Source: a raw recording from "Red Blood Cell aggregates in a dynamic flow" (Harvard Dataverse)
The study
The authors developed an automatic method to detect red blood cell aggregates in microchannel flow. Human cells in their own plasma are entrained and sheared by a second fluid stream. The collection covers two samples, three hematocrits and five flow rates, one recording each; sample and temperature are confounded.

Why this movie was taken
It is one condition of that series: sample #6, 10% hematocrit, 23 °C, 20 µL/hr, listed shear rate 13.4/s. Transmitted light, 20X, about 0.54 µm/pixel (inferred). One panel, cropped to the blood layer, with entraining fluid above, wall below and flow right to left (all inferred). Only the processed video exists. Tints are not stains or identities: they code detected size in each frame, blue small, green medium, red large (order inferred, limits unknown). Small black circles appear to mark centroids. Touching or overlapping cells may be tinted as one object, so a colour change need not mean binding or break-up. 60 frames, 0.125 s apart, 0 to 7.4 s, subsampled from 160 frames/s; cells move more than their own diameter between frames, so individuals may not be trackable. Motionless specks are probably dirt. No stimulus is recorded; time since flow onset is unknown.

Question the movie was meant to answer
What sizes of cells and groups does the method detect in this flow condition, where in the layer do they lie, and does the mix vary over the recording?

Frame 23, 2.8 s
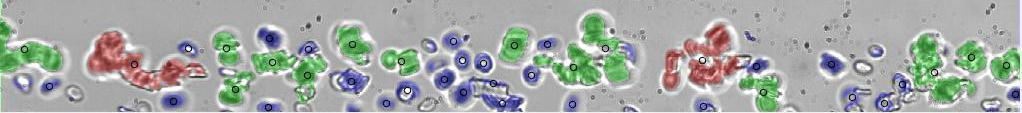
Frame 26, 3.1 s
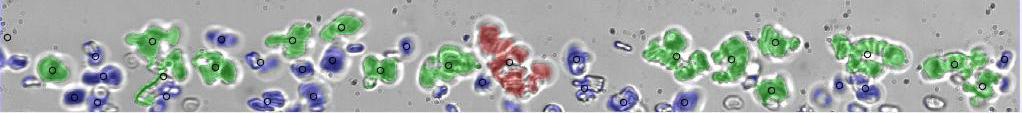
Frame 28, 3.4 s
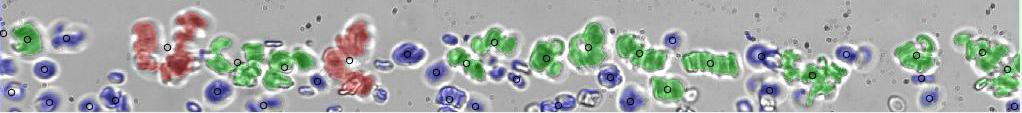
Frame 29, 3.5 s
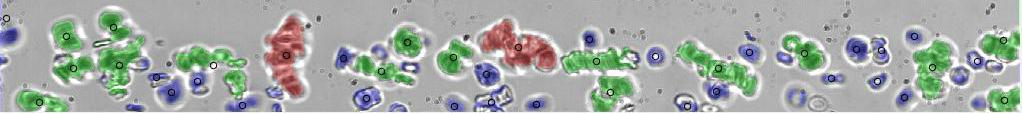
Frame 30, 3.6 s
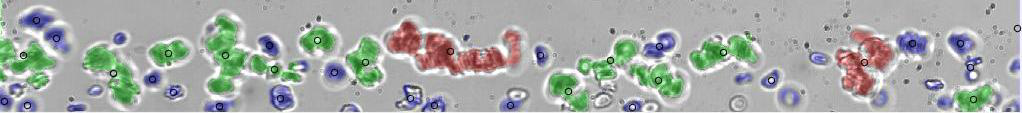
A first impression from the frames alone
A fast edge-on cell crosses the projected position of a slow cluster lobe without changing height or speed. Seen: one thin profile can be matched at 3.1, 3.3, 3.4 and 3.5 s with nearly equal steps of about 93 µm (about 0.74 mm/s) and almost constant height. At 3.3 s it lies just upstream of the cluster's haloed lobe. At 3.4 s it lies downstream of that lobe, at a height the lobe also occupies, and the lobe makes only about 0.3 mm/s. Inference: two objects in one plane could not exchange order like this without deflection, so they probably lie at different depths. This is the movie's most direct evidence that one counted group can contain cells from separate shear planes. The cell also tilts only slightly, from upstream end low to upstream end high. That fits the slow, flow-aligned phase of a tumbling disc, or a plane of weak in-plane shear near the velocity maximum.

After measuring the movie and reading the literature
One red cell seems to overtake a cluster
One sharply focused red blood cell appears to pass across the outline of a slower cell cluster, most likely because the two flow at different depths, an overlap problem the same group has already reported.

In this channel blood is viewed through its depth, so cells at different depths are stacked in one picture. The finding concerns one cell and one crossing. Its key test, a full-rate track with depth, cannot be run here, and a substitute test is inconclusive: equal-step chains of thin profiles at this speed number 2 in the movie, against 1 in reversed time and 0.50 in shuffled frames (p about 0.09). Template matching does not link the profiles uniquely, and frame 29 is matched by eye.

Still, one cell is the simplest reading. Profiles in frames 26 to 28 are 175.5 and 173.8 px apart, followed by about 170 px, with height changing about 2.5 px and tilt changing smoothly. No equally good competitor lies in the row. The cluster lobe moves about 65 px per frame. Between frames 27 and 28 the cell goes from upstream to downstream of the lobe, within rows the lobe occupies.

Overtaking is common in this movie. After removing duplicates, 22 same-row exchanges occur against 2 in reversed time, in 10 of 20 tested frames against 1. It is not a general result for the dataset: 15 against 8, 2 against 0, 0 against 0 and 1 against 0 in the four other movies.

Different depths explain this best, but depth was not measured. The same group's paper gives a 60 µm depth and 4 µm depth of field; under a parabolic profile the lobe would lie about 23 µm from mid-depth if the cell is at mid-depth. Focus supports this for the pair by eye, yet not as a rule: the faster object is sharper in only 14 of 22 exchanges and the correlation is 0.18, about as in reversed time.

The crossing is itself a product of projecting depth onto one image. Subsampling to 8 frames/s makes mistaken identity possible and hides any brief detour. The authors' tint also hides edges.

The tilt changes by about 30-37 degrees, not slightly, and ordinary tumbling at about 9-21 per s explains it. The crossing does not show that a counted group mixes planes: the thin cell is separate from the red object in both frames.

PMC6053157 already states that aggregates in different planes overlap and may affect detected sizes. The named source paper could not be read. What remains is one plausible example of a known limitation.

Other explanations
(1) Different cells matched by accident (about 11%): equal-step chains at this speed are near chance (2 vs 0.50 shuffled, 1 reversed, p about 0.09). Against: step agreement of a few px, smooth one-way tilt, no equally good competitor in the row. (2) Cluster mismatched and really moved about 225 px to the U-shaped cluster (about 2%): against, best forward lobe links are 65 px and dark bodies in that row peak at 66. (3) In-plane detour over the lobe (about 2%): needs at least 27 px up and back within 125 ms with no change in step; not directly excluded at 8 frames/s. (4) Splice or timing fault (under 1%): frame differences are smooth. (5) Tilt from weak shear versus ordinary slow Jeffery phase: ordinary shear suffices; weak shear not excluded.

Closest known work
Nearest: PMC6053157 (opened in passages), same group and type of experiment; states different-plane overlap and its effect on detected size. Left as new: only one traced example and a count of order exchanges. PMC4065105 (opened in passages): cells off the central plane bias red-cell velocimetry low; no tracked overtaking. PMC8767062 (opened in passages): rigid-body tumbling of red cells at low shear, in a more viscous medium; relevant only to tilt.

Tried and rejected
Frame 25: predicted position falls on a red cluster, no thin profile visible; frame 30: off the image. Single-template linking: not unique. Single-step speed matching above 160 px/frame: not above reversed time. Equal-step chains at 150-200 px: near chance, though the same detector finds slow chains well (38 vs 0.60 shuffled at 20-60 px), so it is a working test. Sharpness as a marker of speed: weak. Second crossing at the U-shaped cluster in 28->29: arm links poor (0.65, 0.53), not claimed. Two scripts returned nothing.

